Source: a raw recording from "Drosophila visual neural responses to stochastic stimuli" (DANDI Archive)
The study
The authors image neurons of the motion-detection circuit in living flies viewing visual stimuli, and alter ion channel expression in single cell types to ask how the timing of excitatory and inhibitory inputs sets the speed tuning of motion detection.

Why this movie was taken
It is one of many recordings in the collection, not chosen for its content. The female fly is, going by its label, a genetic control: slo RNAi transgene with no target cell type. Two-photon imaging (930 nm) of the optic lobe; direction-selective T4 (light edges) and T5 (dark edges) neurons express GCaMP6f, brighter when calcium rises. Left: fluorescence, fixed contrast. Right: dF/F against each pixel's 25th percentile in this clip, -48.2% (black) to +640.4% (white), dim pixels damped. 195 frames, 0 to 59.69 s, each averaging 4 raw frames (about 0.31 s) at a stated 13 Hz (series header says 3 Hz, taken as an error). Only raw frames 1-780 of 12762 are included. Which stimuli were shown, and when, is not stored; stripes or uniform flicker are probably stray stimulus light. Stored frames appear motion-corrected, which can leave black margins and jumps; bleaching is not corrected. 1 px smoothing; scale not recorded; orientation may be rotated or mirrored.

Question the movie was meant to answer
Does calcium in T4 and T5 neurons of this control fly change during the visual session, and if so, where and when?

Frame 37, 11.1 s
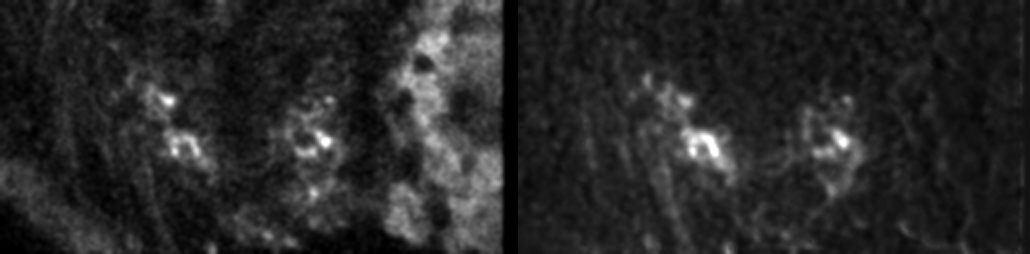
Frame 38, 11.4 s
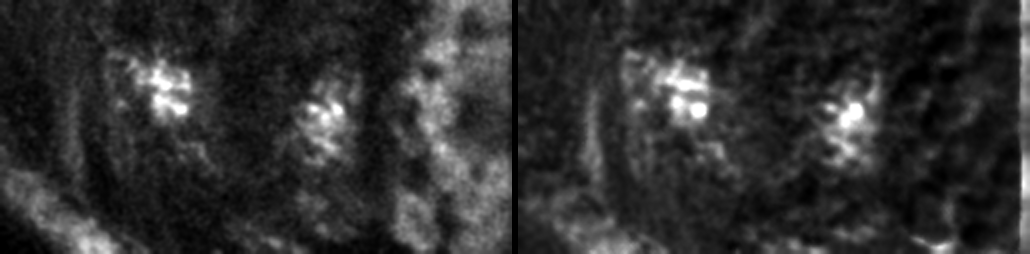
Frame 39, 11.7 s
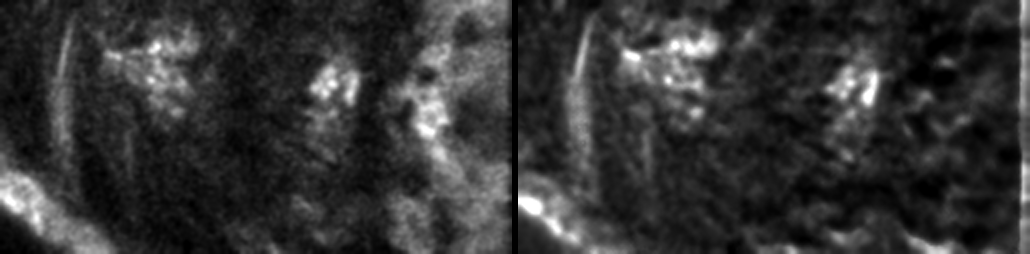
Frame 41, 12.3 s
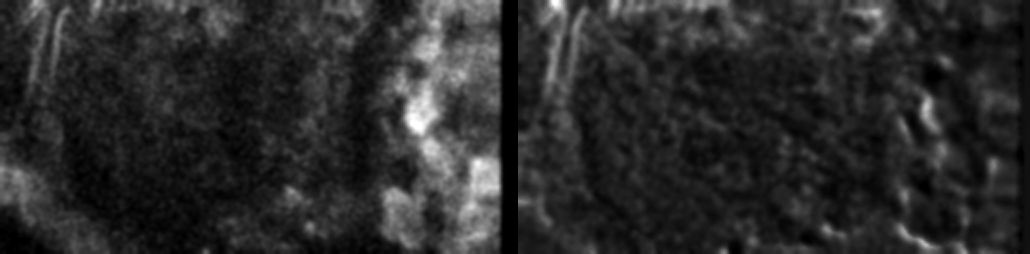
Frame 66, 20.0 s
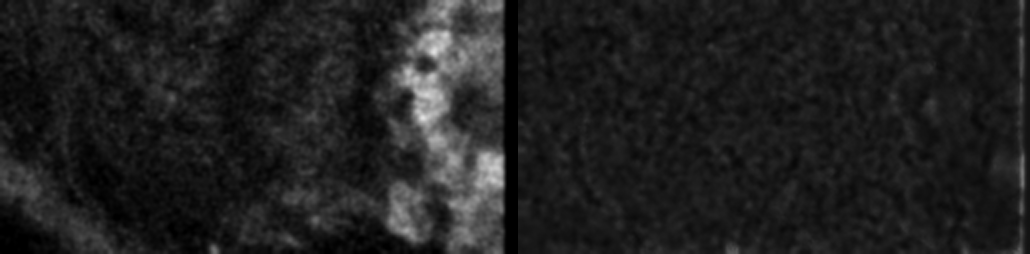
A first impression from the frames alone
Alternate responses light two different fibre paths, which may separate T4 from T5 pathways. Seen: in responses 1, 3 and 5 the active fibres run steeply and lie beside, or end in, the corner band, which lights as a wave. In responses 2 and 4 (23.1-23.4 s, 47.1-47.7 s) they run obliquely, roughly parallel to the corner band without joining it, and the band stays near rest or rises only briefly. The fibre path follows odd versus even order, not direction of travel, because each direction contains both kinds. Known: T4 axons reach the lobula plate from the medulla and T5 axons from the lobula. Guess: light and dark edges alternate, so the two paths are T4 and T5 axons. The notes saw the different path only in response 2; its return in response 4 makes it a pattern.

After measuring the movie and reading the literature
Light and dark edges light different fibre bundles
In one fly's visual brain, five successive motion responses mainly alternate between two sets of nerve fibres, and stray screen light indicates that the alternation follows light versus dark moving edges, as the textbook wiring of T4 and T5 neurons predicts.

T4 and T5 are the fly's first motion-direction cells. Both have cell bodies beside the lobula plate and end in its layers, but T4 collects light-edge signals in the innermost medulla and T5 dark-edge signals in the lobula. The first reader saw successive responses use two fibre paths in alternation and guessed T4 and T5. No stimulus log and no single-cell-type line is available, so the cell names stay inferred.

The alternation is largely there. Masks drawn on responses 1 and 2 predict the dominant path in 3 of 3 held-out responses. But response 4 is mixed: it opens on the steep path, then switches to the oblique one, with a small rise of the corner band. Map correlations of 0.69 and 0.52 exceed quiet-window chance; 0.44 and 0.38 do not. Direction behaves differently: it sets the neuropil layers. Image shifts are larger in odd responses; both paths are visible before them, though a numerical repeat on barely shifted frames was inconclusive.

The polarity can be read from the movie. Background steps up at odd and down at even responses in 6 of 6 movies, and does so outside the tissue in 3 of 3 checked. It is therefore stray screen light: odd stimuli leave the screen bright, even ones dark.

The corner band is odd-dominated in 3 of 3 informative flies. In another fly, 15983294, an opposite edge band lights only in even responses (10.1 and 5.1 SD, against at most 0.8), while the lower band lights only in odd ones. That is what T5 dendrites in the lobula and T4 dendrites in the medulla should do. Fibre maps sort by parity clearly in that fly but not in 15982245, and two further flies were too weak.

The best reading is T4 for the band and steep fibres, T5 for the oblique fibres; the fibre part is less secure than the band part. It is textbook wiring: electron microscopy places T4 neurites in medulla bundles and T5 neurites in separate lobula sheets (PMC6797552), and polarity and layer rules are established (PMC5582866). Averaging and peak projection could blur paths together, as in response 4, but could not make the alternation. The source paper could not be opened. What remains new is only that the split is visible as calcium in fibres of a mixed line, plus a practical gain: stray light recovers the missing stimulus polarity.

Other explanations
1. One fibre population lit at different map positions, phases or directions (about 8%). For: R1 and R3 light partly different steep fibres; R4 uses both paths in turn; low-shift maps of R1 and R3 do not match. Against: R1/R2 and R3/R4 share direction and layers, yet full fibre maps correlate only 0.05 and 0.02, and the oblique fibres do not reach the band.
2. Focal shift or registration error in strong responses (about 3%). For: odd responses shift more, and the low-shift quantitative repeat was inconclusive. Against: both path types are visible in barely shifted frames, and the two bands dissociate in another fly, which a single focal shift would hardly do in both directions.
3. Odd responses are merely stronger (about 2%). For: most odd neuropil peaks are larger. Against: R3's neuropil peak is smaller than R4's (18 against 28 SD) but its band peak is tenfold larger; the even-only band in 15983294.
4. T4 and T5 both respond to both polarities to some degree, so the split is graded (compatible with the main reading). For: R4's early band and steep-fibre activity. Not separable from residual light-edge content in that stimulus without logs.
5. Background step is pooled fluorescence: excluded in the 3 of 3 movies with an off-tissue corner checked.

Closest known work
Nearest: PMC6797552 (opened), EM of the second optic chiasm: T4 neurites in medulla bundles to M10, T5 neurites in glia-separated lobula-lobula plate sheets. Same: two physically separate fibre paths. Differs: fixed anatomy without activity. Left as new: only that the split can be seen as calcium in the fibres of a line labelling both cells.
PMC5582866 (opened): T4 ON with dendrites in the proximal medulla, T5 OFF with dendrites in the lobula, subtypes in four lobula plate layers, citing Maisak et al. 2013. Same: polarity split and layers. Differs: the passages read record lobula plate terminals.
PMC5047565 (opened): calcium maps of T4/T5 terminals by direction. Same: direction-specific layers. Differs: the passages read do not separate fibres.
PMC4496578 (search listing only; not opened): ON and OFF pathways via T4 and T5.

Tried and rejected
Unaligned display-panel peak maps: blurred by image shifts, replaced by aligned, background-subtracted maps. Mean orientation alone: R5 gave an intermediate 75 degrees. Low-shift unaligned maps: inconclusive. Fibre maps in other movies: clear in 15983294, not parity-sorted in 15982245, too weak in 15982919 and 15982816. Band in 15982816: at most 2.9 SD. Even null in 15982919: discarded because its neuropil positive control failed. PROCESSING: 4-frame averaging mixes about 0.3 s, and peak projection merges successive paths within a response; it hid R4's steep start, found only by splitting R4. Neither can create an order-dependent alternation, nor the off-tissue light steps. The excerpt (780 of 12762 raw frames) limits this to one cycle and a fragment of the next. Searches found nothing closer.

